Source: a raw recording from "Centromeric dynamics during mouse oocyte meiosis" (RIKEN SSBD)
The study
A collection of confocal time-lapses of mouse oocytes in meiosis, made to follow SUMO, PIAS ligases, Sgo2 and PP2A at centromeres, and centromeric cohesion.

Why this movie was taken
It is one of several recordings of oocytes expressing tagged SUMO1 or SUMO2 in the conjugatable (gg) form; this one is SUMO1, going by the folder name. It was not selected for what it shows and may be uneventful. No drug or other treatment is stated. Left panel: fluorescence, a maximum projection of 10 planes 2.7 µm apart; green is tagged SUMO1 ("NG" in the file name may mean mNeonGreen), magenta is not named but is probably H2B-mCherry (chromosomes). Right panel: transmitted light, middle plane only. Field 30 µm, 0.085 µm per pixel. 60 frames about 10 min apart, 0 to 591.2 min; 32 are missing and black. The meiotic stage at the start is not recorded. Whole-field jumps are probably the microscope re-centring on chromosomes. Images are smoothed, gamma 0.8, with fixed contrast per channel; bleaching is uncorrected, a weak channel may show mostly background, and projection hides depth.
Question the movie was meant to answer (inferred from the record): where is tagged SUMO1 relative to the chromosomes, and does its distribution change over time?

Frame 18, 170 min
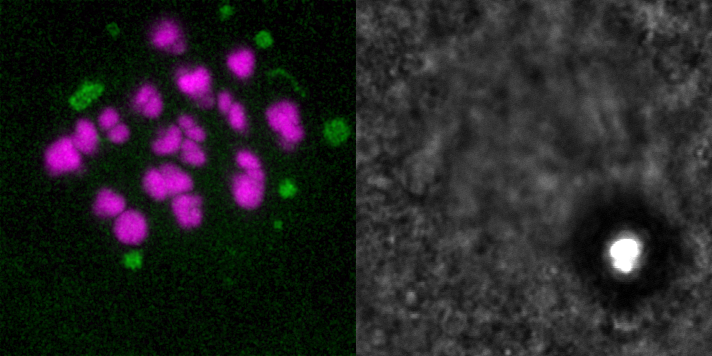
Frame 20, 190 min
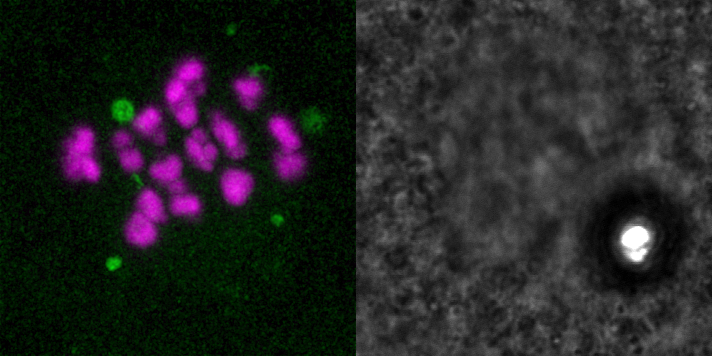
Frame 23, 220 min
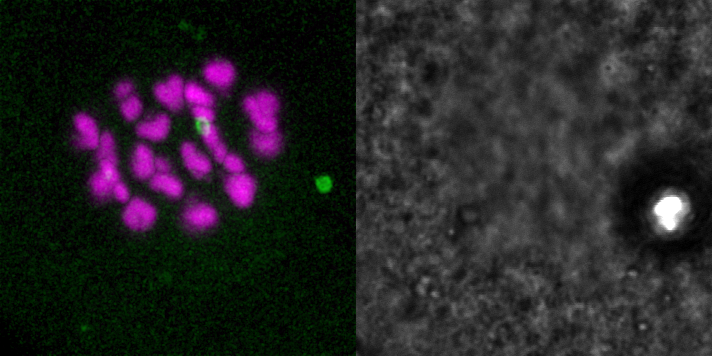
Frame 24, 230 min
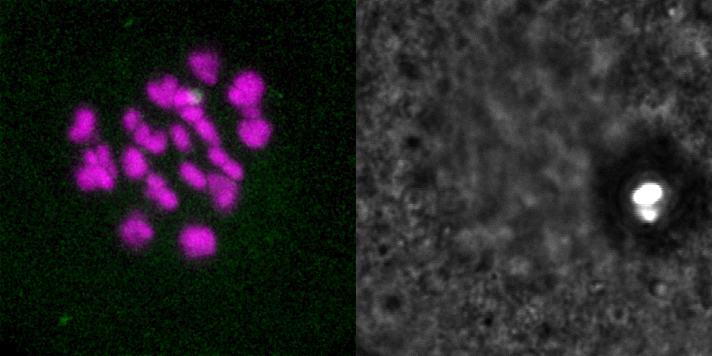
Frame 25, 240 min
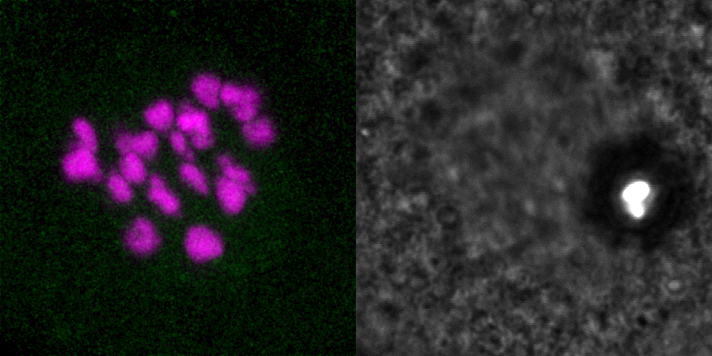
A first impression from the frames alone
SUMO1 bodies form after nuclear breakdown, encircle the bivalents, and are gone before stable alignment. Seen: at 40 min SUMO1 shows only broken rim arcs, one small focus and a streak. At 170 min at least seven bodies of about 0.7-3 µm lie around the bivalents, not on them. There are fewer at 190-220 min and none at 240 or 271 min. The earlier notes record that other SUMO1 oocytes repeat this, while one SUMO2 oocyte shows far fewer. Known: SUMO1-modified RanGAP1 sits at pores and annulate lamellae in other cells, and PML gathers with SUMO in mouse oocytes. Inference: the bodies could be nuclear-envelope remnants, PML-type assemblies or SUMO1-coated microtubule-organising material. Their loss before alignment suggests regulated disassembly or deSUMOylation. Bleaching poorly explains the loss, because the diffuse cloud persists.

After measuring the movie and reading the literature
SUMO1-marked nuclear rim crumples into vanishing round bodies
In all four SUMO1 mouse egg cells examined, round SUMO1 bodies lay around the dividing chromosomes and later vanished; in the three filmed early enough they appeared to come from the torn rim of the nucleus, and neither of two SUMO2 cells showed them.

What was not tested comes first: no pore, RanGAP1, membrane, PML or tubulin marker was imaged, there is no non-conjugatable SUMO1, and sheets were not tracked one by one. Identity and mechanism below are inferred.

What is seen is solid. In the main oocyte ten SUMO1 bodies lie around the chromosomes at 170 min, seven at 190, six at 220, two at 230 and none in sampled frames from 240 to 350 min. They are unsaturated, up to 2.5 um across, and accompanied by thin curved sheets. Bodies appear and are lost in 4 of 4 SUMO1 oocytes.

Frames before 170 min are missing in the main movie, but 3 of 3 replicates cover this window. In L4 a broken rim at 60-70 min folds into sheets at 90-130 min, thickens, and is rounded pieces by 170 min. L7 and L5 follow the same order with gaps. The best reading is therefore old nuclear envelope, torn and rolled up, rather than new cytoplasmic assemblies, PML-type bodies or microtubule-organising material.

Several measurements temper the first description. A profile test supports hollowness for only a few bodies. Some bodies overlap chromosomes or lie inside their radius. In L5 they outlast the first plate-like arrangement, so 'before stable alignment' is loose. A few tiny specks return after the count reaches zero. Cytoplasmic signal is flat in L1 during the loss and falls by a quarter in L4, but about halves in L7, so bleaching or focus contributes there. Some bodies may leave the field. Regulated disassembly and deSUMOylation are guesses.

Neither of two SUMO2 oocytes shows these bodies. SUMO1 bodies pasted in at equal relative brightness were recovered; at 30% most were missed, at 10% nearly all. So SUMO2 is absent or much weaker, with frames missing in both series. An early single intranuclear focus occurs with both SUMOs and fades; it is a separate structure.

The nearest paper opened, PMC9194678, shows SUMO1 at the nuclear membrane of mouse oocytes resisting E1 inhibition. SUMO1-RanGAP1 on pores and annulate lamellae (PMC4671610 abstract) is a plausible carrier, although pore complexes usually disassemble as division begins. Folded, persistent envelope pieces are known in starfish oocytes. What remains new is the after-breakdown fate of the SUMO1 signal, lasting roughly 2.5-3.5 h from crumpling rim to last body, and its brightening, which projection and compaction may partly cause.

The source paper could not be found or read. The decisive test is RanGAP1 or a nucleoporin with a membrane marker, finer z-steps, and non-conjugatable SUMO1.

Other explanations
1. New annulate lamellae or cytoplasmic vesicles recruiting SUMO1: about 8%. For: brightness rises; pore complexes are in both. Against: near-continuous series from the rim in L4. Not sharply separable once sheets fold.
2. PML-type or other SUMO condensates: about 3%. For: one early intranuclear focus in SUMO1 and SUMO2 oocytes. Against: that focus fades and is separate; later bodies follow sheets and lack SUMO2.
3. SUMO1 on microtubule-organising material: about 2%. For: perinuclear, and such material fragments into ribbons (PMC4501430 abstract only). Against: lost rather than gathered at poles; no tubulin or pericentrin channel.
4. Overexpression or tag aggregates: about 2% as sole cause of the bodies. Against: SUMO2 with the same tag (by file name) does not do it. But expression levels are unknown and exaggeration by overexpression is not excluded.
Separate question, the loss: bleaching, focus or field exit as its main cause, about 10%. Cytoplasm is flat in L1 and falls by about a quarter in L4, but roughly halves in L7. L4's largest body shrinks from 4.0 to 1.0 um over successive frames. Individual bodies may leave the 30 um field.
Separate question, SUMO2 absence: a weaker SUMO2 signal on the same structures (30% or less of the SUMO1 ratio) would mostly be missed.

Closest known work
NEAREST, opened in passages: PMC9194678. Mouse GV/maturing oocytes; SUMO1 antibody stains the nuclear membrane, remaining after the E1 inhibitor ML-792 (Fig. 4D). Same: SUMO1 at the oocyte envelope. Left as new: what happens to that SUMO1 after the rim breaks (sheets, round bodies, loss) and its absence with SUMO2; not found in the passages read.
PMC7028370 (opened in passages): starfish oocyte envelope rupture; pore-stained fragments, and large folded membrane pieces persisting long after breakdown when actin assembly is blocked. Same: folded oocyte envelope remnants. Differs: species, marker, perturbation.
PMC4671610 (opened in passages; RanGAP1 statement from its abstract): SUMO1-RanGAP1 at nuclear and annulate-lamella pores. Differs: cultured cells; says pore complexes disassemble at mitotic onset.
PMC11503394 (opened in passages): mouse oocyte review; Nup160 at the envelope, then karyosphere, then spindle poles. Differs: no SUMO1 and no such bodies in the passages read.
PMC12246119 (abstract only): RanBP2/SUMO1-RanGAP1/Ubc9 stays intact in mitosis and goes to kinetochores and spindle; no obvious chromosome accumulation here.
PMC4616058, PMC4501430 (abstracts only): SENP3 and spindle; MTOC fragmentation.

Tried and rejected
Saturation: rejected for main frames 18-24. Bleaching: rejected for L1, unlikely as main cause in L4, less clear in L7 where cytoplasm halves. SUMO2 insensitivity: rejected at equal ratio, not below about 30%. Hollow-profile statistic: inconclusive for most bodies. Time-0 rim profile: weak; time-0 frames are much brighter and were not used for timing. Transmitted-light match: none evident.
PROJECTION, DISPLAY AND EXCERPTING: maximum projection can lay bodies at other depths beside or onto chromosomes, so ring position and overlap are two-dimensional only; it can brighten edge-on sheets, so the brightness rise and total signal are not quantitative; smoothing can blur solid versus hollow. It cannot by itself make 1-4 um bodies appear and vanish in 4 of 4 oocytes. Black-clipped display makes body-to-cytoplasm ratios approximate. Missing frames hide L1's formation and parts of L5, L7 and both SUMO2 series. Exact breakdown time could not be measured, so movies are not aligned to it.

